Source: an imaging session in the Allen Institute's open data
# A patch of visual cortex behind a wandering eye

A mouse watched the same 30-second film thirty times, and the upper layers of its primary visual cortex answered differently each time. Such changes are commonly put down to arousal, to running, or to a slow drift of the neural code. In this animal the strongest measured cause was where the eye pointed. Two viewings half an hour apart evoked patterns as similar as two viewings minutes apart, provided the gaze was the same. A gaze difference of about ten degrees halved that similarity.

The same cells held a second surprise. While the mouse stood still, a moving grating that filled the screen did not raise their average activity at all. They were busier in the blank second after it vanished. When the mouse ran, the order reversed.

## The circuit and the experiment

Excitatory neurons in layer 2/3 of primary visual cortex combine input from layer 4, from their neighbours and from other areas, under the control of local inhibitory cells. Each responds to a small part of the retinal image, its receptive field, and passes the result to higher visual areas.

This session, from the Allen Institute's V1 Deep Dive, followed such neurons for an hour in one head-fixed, six-month-old female mouse. She had no task and ran for 23% of the time. The neurons made the calcium indicator GCaMP6s and were imaged six times a second at six depths, from 146 to 226 µm. Counting cells seen at several depths only once leaves 1,165 neurons. Activity below means firing inferred from calcium, often given as a multiple of the population's level during five minutes of plain grey screen. It includes some glow from the surrounding axons and dendrites, called neuropil.

The stimuli were drifting gratings, either full-screen or in a 30° patch over the receptive fields, along with flashed light and dark spots, photographs and the film. The film drove 48% of cells reliably. Photographs evoked selective responses in 45%, grating patches in 35% and full-screen gratings in 27%. Spots revealed a receptive field in 26%, and two thirds of those cells favoured dark over light. All measurements come from this one session, and other work is marked as such.

## Gaze decides whether a cell fires, and when

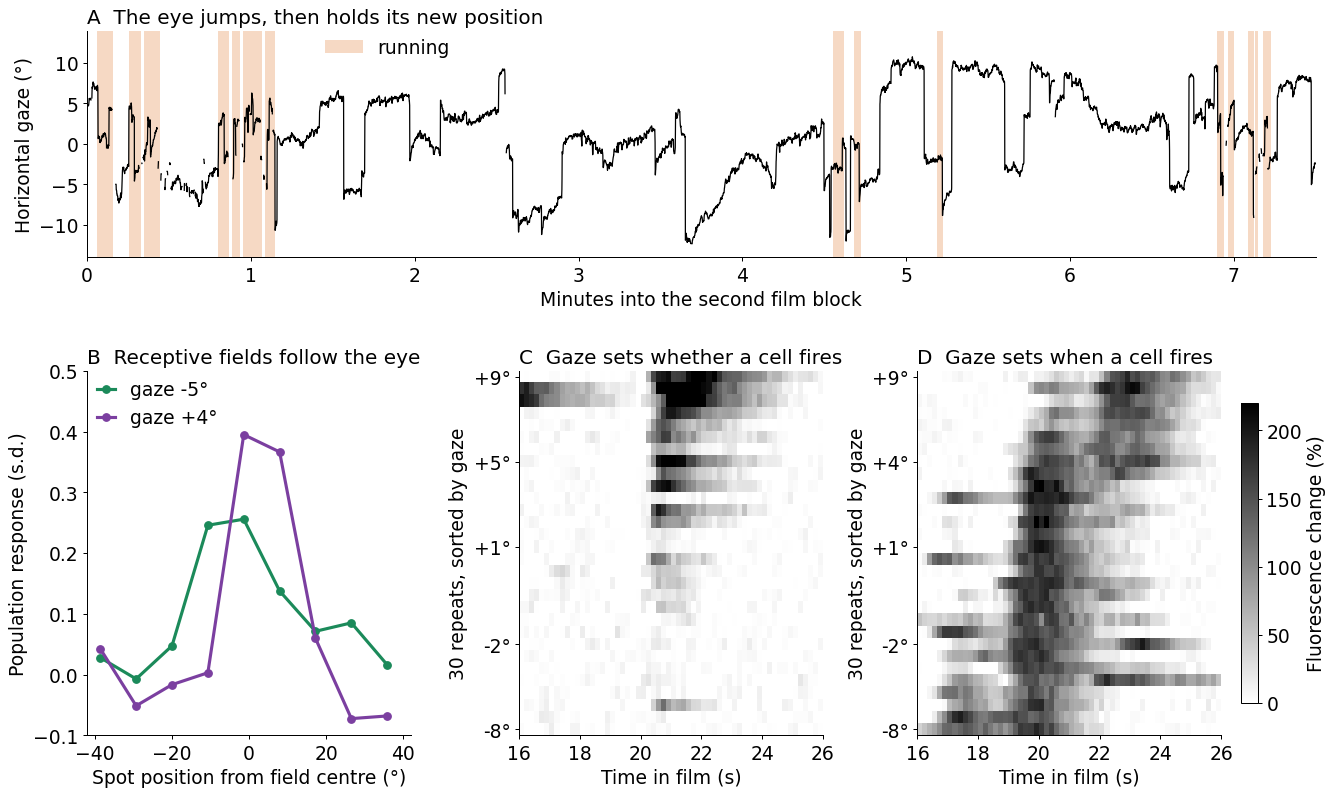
The eye moved in quick jumps, or saccades, and often held its new position for tens of seconds (panel A). There were at least 356 saccades, with a median size of about 6.5°. They came about 3 times a minute during standing and 15 times a minute during running. For 95% of the time, gaze stayed within a range about 17° wide and 5° high.

Receptive fields moved across the screen with the eye (panel B), and that movement sets the approximate degree scale used here. For this piece of cortex, 17° is a long way. Receptive field centres shifted only about 15° horizontally from one edge of the imaged area to the other. A large change of gaze therefore handed an object from the cells at one edge to those at the other.

In 20% of the 559 film-driven cells, the size of the main response rose or fell with gaze. The corresponding share was 9% for running speed, 7% for pupil size and 4% for time in the session, with 1% expected by chance. The cell in panel C, one of the clearest, looks unreliable until its trials are ordered by gaze. It then proves to be strongly driven with the eye to one side and almost silent with the eye to the other.

Gaze also moved responses in time (panel D). Of 126 cells that fired dependably enough to be timed, 42 fired earlier or later according to eye position, against none when gaze was shuffled. The median shift in these cells was 32 ms per degree, or a third of a second for a 10° change. Cells responding to the same stretch of film tended to shift together. All nine such cells peaking between 5 and 11 seconds shifted one way, and all nine peaking between 16 and 24 seconds shifted the other way.

The likely mechanism is geometric. An object moving across the screen reaches a displaced receptive field sooner or later, depending on its direction of travel. The median shift would fit motion at about 30° per second. The film's frames were not available, so this remains an inference.

## The population pattern follows the retinal image

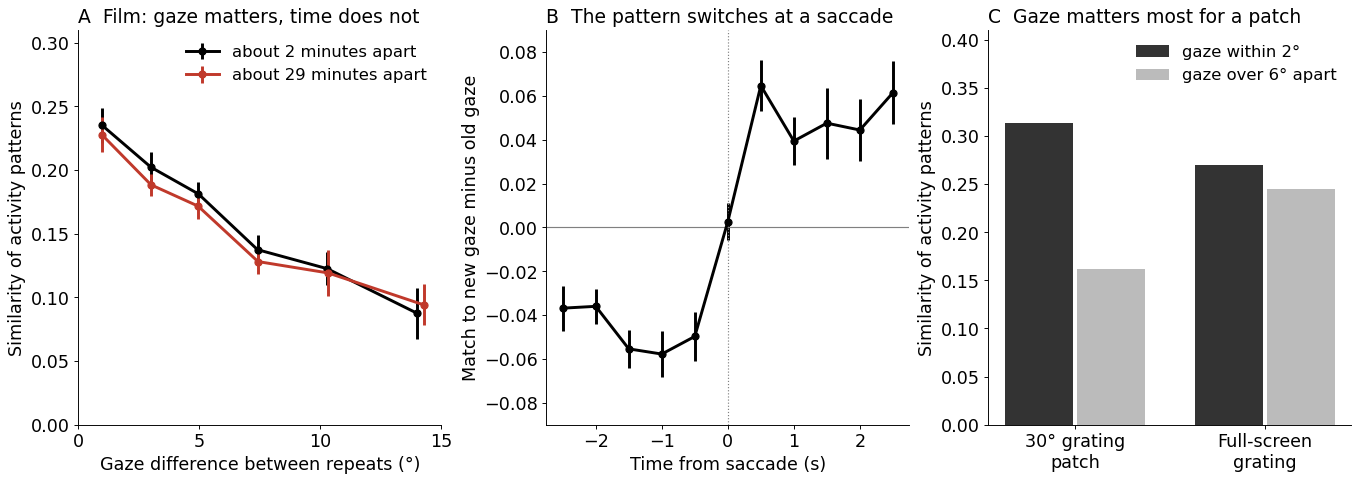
Similarity here is the correlation between two patterns of activity across the film-driven cells, during the same second of film on different viewings. With the mouse standing and the eye steady, it was 0.23 when gaze matched to within 2°. It fell to 0.11 when gaze differed by more than 9° (panel A). Gaze difference accounted for 17% of the variation in similarity between pairs of viewings. Pupil size accounted for 2%, and running and elapsed time for under 1% each. Running was not irrelevant: at matched gaze, a running and a standing viewing had a similarity of 0.19.

Eye position might merely mark some slow change of brain state, but the timing argues against that. Around 33 isolated saccades, the population first resembled other viewings made at the old gaze. Half a second after the jump, it resembled viewings made at the new gaze (panel B). The change went in this direction for 31 of the 33.

The effect also depended on what was on the screen. A grating patch has edges, so moving the eye changes which cells see it. A gaze difference above 6° cut similarity for patches from 0.31 to 0.16. A full-screen grating looks much the same wherever the eye points, and its similarity fell only from 0.27 to 0.25 (panel C). On a grey screen, the dependence on gaze was about one twentieth as steep as during the film. The cells thus seem to report a displaced image, with little sign of a standing signal for eye position itself.

Most variability in single cells nevertheless remains unexplained. The average of other viewings predicted 8.3% of a cell's moment-to-moment variance, and knowing gaze raised that only to 9.8%.

## A new stimulus evokes a burst, but the film code holds for half an hour

Stimulus blocks opened with a brief burst. In the seven blocks that allowed the comparison, the first stimulus evoked 2 to 11 times as much activity as later showings of the same stimulus, with a median of 4. Large calcium signals, clear of the neuropil, appeared in 4–17% of cells, against 2–5% later. The biggest bursts coincided with running, and the three openings during standing gave 2 to 3 times the later response. Each opening also followed at least two seconds of blank screen. Rested synapses, or a brief alerting signal, could let the first stimulus reach cells that later ones cannot.

Activity also declined slowly early in the session. During the first block of full-screen gratings, with the mouse standing, it fell from 1.45 times the grey level in the first minute to 0.87 after two minutes. But it was already about 1.6 in the 15 seconds before the first grating, so this may reflect settling at the start of the session rather than adaptation to gratings. The second block, 45 minutes later, started low and changed little, from 1.02 to 0.95. The circuit did not simply tire, because activity during the film rose between its two blocks, from 1.11 to 1.31.

The identity of the cells signalling each moment of film was stable. At matched gaze, similarity was 0.23 for viewings a few minutes apart and 0.23 for viewings about 29 minutes apart, with an uncertainty of about 0.03 on the difference. Only viewings within about a minute of each other were somewhat more alike, at 0.27.

Other work shows that film responses drift over weeks (Marks and Goard, 2021), and that changes in arousal and running can pass for drift within a session (Sadeh and Clopath, 2022). This session says nothing about weeks. It does show that a held eye position can produce a lasting change in the cortical pattern that needs no change in the circuit.

## Saccades leave a directional signal even on a blank screen

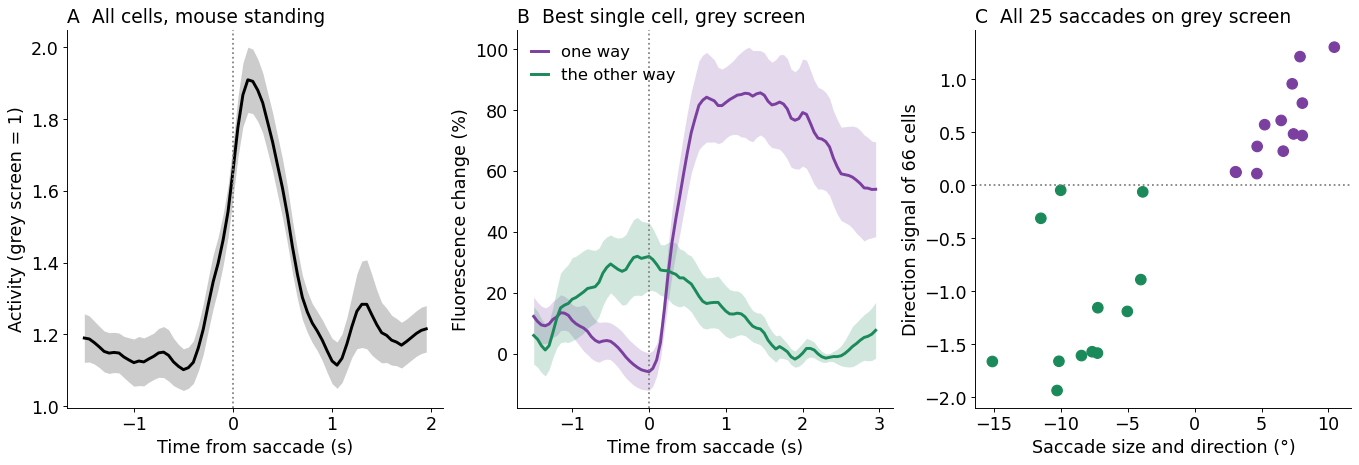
The cells also fired at the jump itself. Around 113 saccades made while standing, population activity rose by 53% and returned to baseline within a second (panel A). The apparent rise before the saccade lies within the timing blur of inferred firing, so it is not evidence of anticipation. On the grey screen, where a saccade should barely change the image within the receptive fields, activity still rose by 41%.

A small group of 66 cells, about 6% of the population, distinguished the two directions of saccade during visual stimulation. Of these, 56 preferred the same direction. Their preferences carried over to the grey screen. The best single cell gave large, long calcium signals after saccades in one direction (panel B). Together, such cells typically signalled the correct direction for about four in five grey-screen saccades, none of which had been used to pick them.

Panel C shows the best case, with all 25 correct. Looser or stricter choices of cells gave 20 to 24, and fully removing the neuropil gave 19 to 21. Fifteen of the 25 came during running. Saccades also tend to alternate, and activity before the jump already gave the direction about 60% of the time. During visual stimulation, only about two thirds of held-out saccades were read correctly, perhaps because visual responses mask the signal.

Miura and Scanziani (2022) showed that mouse visual cortex receives a non-visual, direction-specific saccade signal from the pulvinar, a nucleus of the thalamus. That input is a likely source here. However, head-fixed mice also try to turn their heads when they make saccades (Zahler and colleagues, 2021), and the screen's edges move on the retina. This recording cannot separate those contributions.

## Large gratings suppress many cells, which then rebound

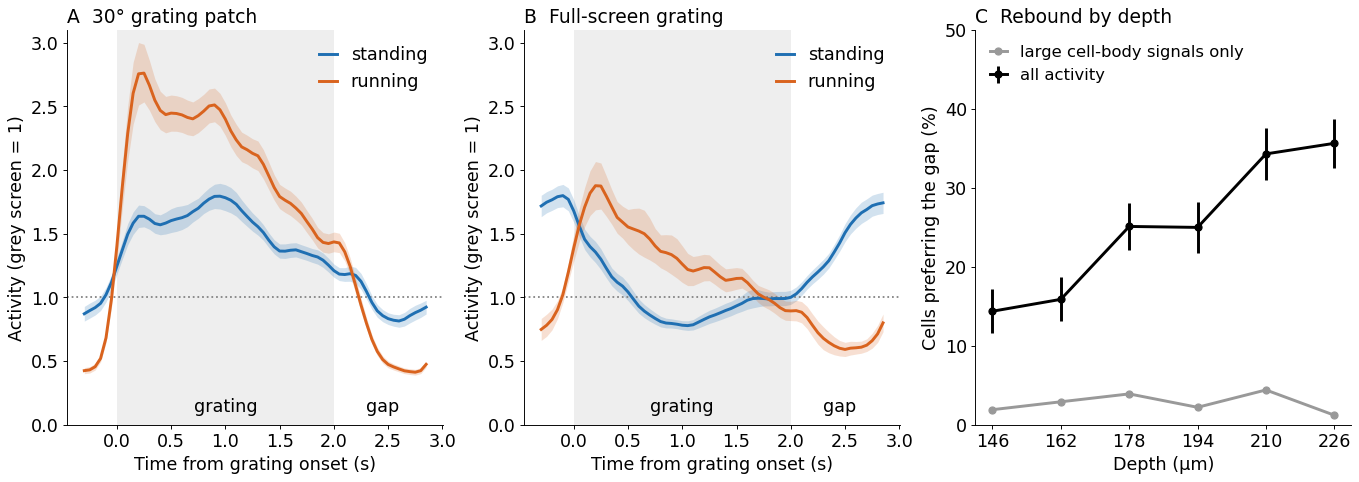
In the standing mouse, a grating patch raised population activity to 1.56 times the grey level (panel A). The full-screen version left it at 1.00, although cells tuned to it fired at about 13 times their own grey rate for their favourite grating. Among 544 cells tuned to either, 51% responded at least twice as strongly to their best patch as to their best full-screen grating, and 22% showed the reverse. This is the familiar suppression of a cell by stimuli around its receptive field.

The time course was less expected (panel B). After its onset, the full-screen grating held the population at 0.91 times the grey level. In the one-second gap that followed, activity climbed to an average of 1.48 and was still near its peak when the next grating arrived. In all, 304 cells (26%) were reliably more active in the gap than during the grating, and only 51 showed the opposite across gratings as a whole. Stricter removal of neuropil lowers the gap-preferring share to 5–16%. Gap-preferring cells identified in one block behaved the same way in the other. Gratings pushed their pooled activity down to about a third of its grey-screen rate, and it then overshot that rate by about 40%.

Stronger suppression went with a stronger rebound. The finer of the two gratings held the population at 0.77 and was followed by 1.67. The coarser held it at 1.06 and was followed by 1.29. The rebound in these cells carried no detectable trace of the grating's direction or orientation. It therefore differs from the orientation-selective late response that follows a brief flash (Funayama and colleagues, 2015). It also survived the exclusion of trials with saccades. On the four standing trials followed by a longer blank, the rise came later but still reached 1.6 to 2.0. The gap otherwise always lasted one second, so anticipation of the next grating may contribute.

Running reversed the pattern. Activity was then 1.31 during the grating and 0.64 in the gap. The gap exceeded the grating on 71% of 159 standing trials, but on only 4 of 29 running trials. Most of those running trials came from three bouts, and the pupil was wide during them, so locomotion and arousal cannot be separated. The quiet gap was close to the running mouse's ordinary baseline. On the plain grey screen, activity was 0.73 during 36 seconds of running, against 1.04 during standing.

A plausible mechanism is release from broad inhibition. In other work, somatostatin interneurons suppress layer 2/3 when stimuli are large (Adesnik and colleagues, 2012). VIP interneurons, which are active during running, inhibit them in turn (Millman and colleagues, 2020). My guess is that excitatory cells recover from adaptation while they are held down and overshoot when released.

Running is reported to weaken surround suppression (Ayaz and colleagues, 2013), and this session is compatible with that. Running raised total activity by about 40% under both patches and full-screen gratings, leaving their ratio near 1.6, but it did so from a lower baseline. Measured above the grey level in the same state, full-screen gratings added nothing during standing. During running they added about 40% as much as patches did, or 29% and 63% in the two blocks.

## The rebound grows with depth, at least in the surrounding fibres

The share of gap-preferring cells rose from 14% at 146 µm to 36% at 226 µm (panel C above). That is a steep change over 80 µm within one layer. It appeared in both grating blocks and among both faint and clear cells. By contrast, the preference of tuned cells for patches over full-screen gratings did not change with depth.

Whether this gradient belongs to the cell bodies is uncertain. The neuropil rebounded too, nearly four times as strongly at the bottom of the volume as at the top. When only large calcium signals that stood clear of the neuropil were counted, the population still rebounded, from 1.00 to 1.46, and running still reversed it. But only 32 cells then passed individually, and they showed no depth trend. The rebound therefore includes real firing of cell bodies, while its depth gradient rests on small signals and on the fibres around them.

Deeper layer 2/3 cells are known to receive more input from layer 4 (Weiler and colleagues, 2022). One guess is that part of the rebound arrives from below.

## Different stimuli recruit largely independent, intermingled sets of cells

In all, 87% of cells responded selectively to at least one of the five kinds of stimulus, and nine cells did so to all five. That is close to the 90% and six cells expected if each kind drew its cells independently. The most active tenth of the population produced about 30% of the activity under any one kind, and its membership changed with the stimulus. For gratings, spots and film, 63–75% of that top tenth was back in the top tenth when the same stimulus returned 20 to 45 minutes later. Patches and full-screen gratings shared about a third. Between gratings, spots, photographs and film, the overlap was just 6–20%, where chance is 10%.

Being tuned to gratings said nothing about whether a cell followed the film. Spots and full-screen gratings even tended to select different cells: 60 responded to both, against 87 expected for cells of the same signal quality. This would follow if the cells best driven by a small isolated spot are also those most suppressed by a large pattern.

Neighbouring cells were only slightly more alike than distant ones. Film responses correlated at 0.046 for cells 20–40 µm apart and at 0.026 for cells more than 250 µm apart. A cell's correlation with itself across separate sets of viewings was 0.61. Shared fluctuations on the grey screen fell similarly gently, from 0.014 to 0.010, and gap-preferring cells formed no obvious clusters. Much of even this shallow slope seems to be shared neuropil, since removing it more fully left film correlations of 0.024 and 0.017.

Gaze probably mattered so much because each cell is selective for a small piece of the image. A typical receptive field here was only about one spot, or 9°, across, not much more than a saccade. Moving the image by a few degrees therefore replaces part of the active group with other cells. In this mouse, each retinal image evoked a noisy but stable pattern, and the eye kept changing which image arrived.

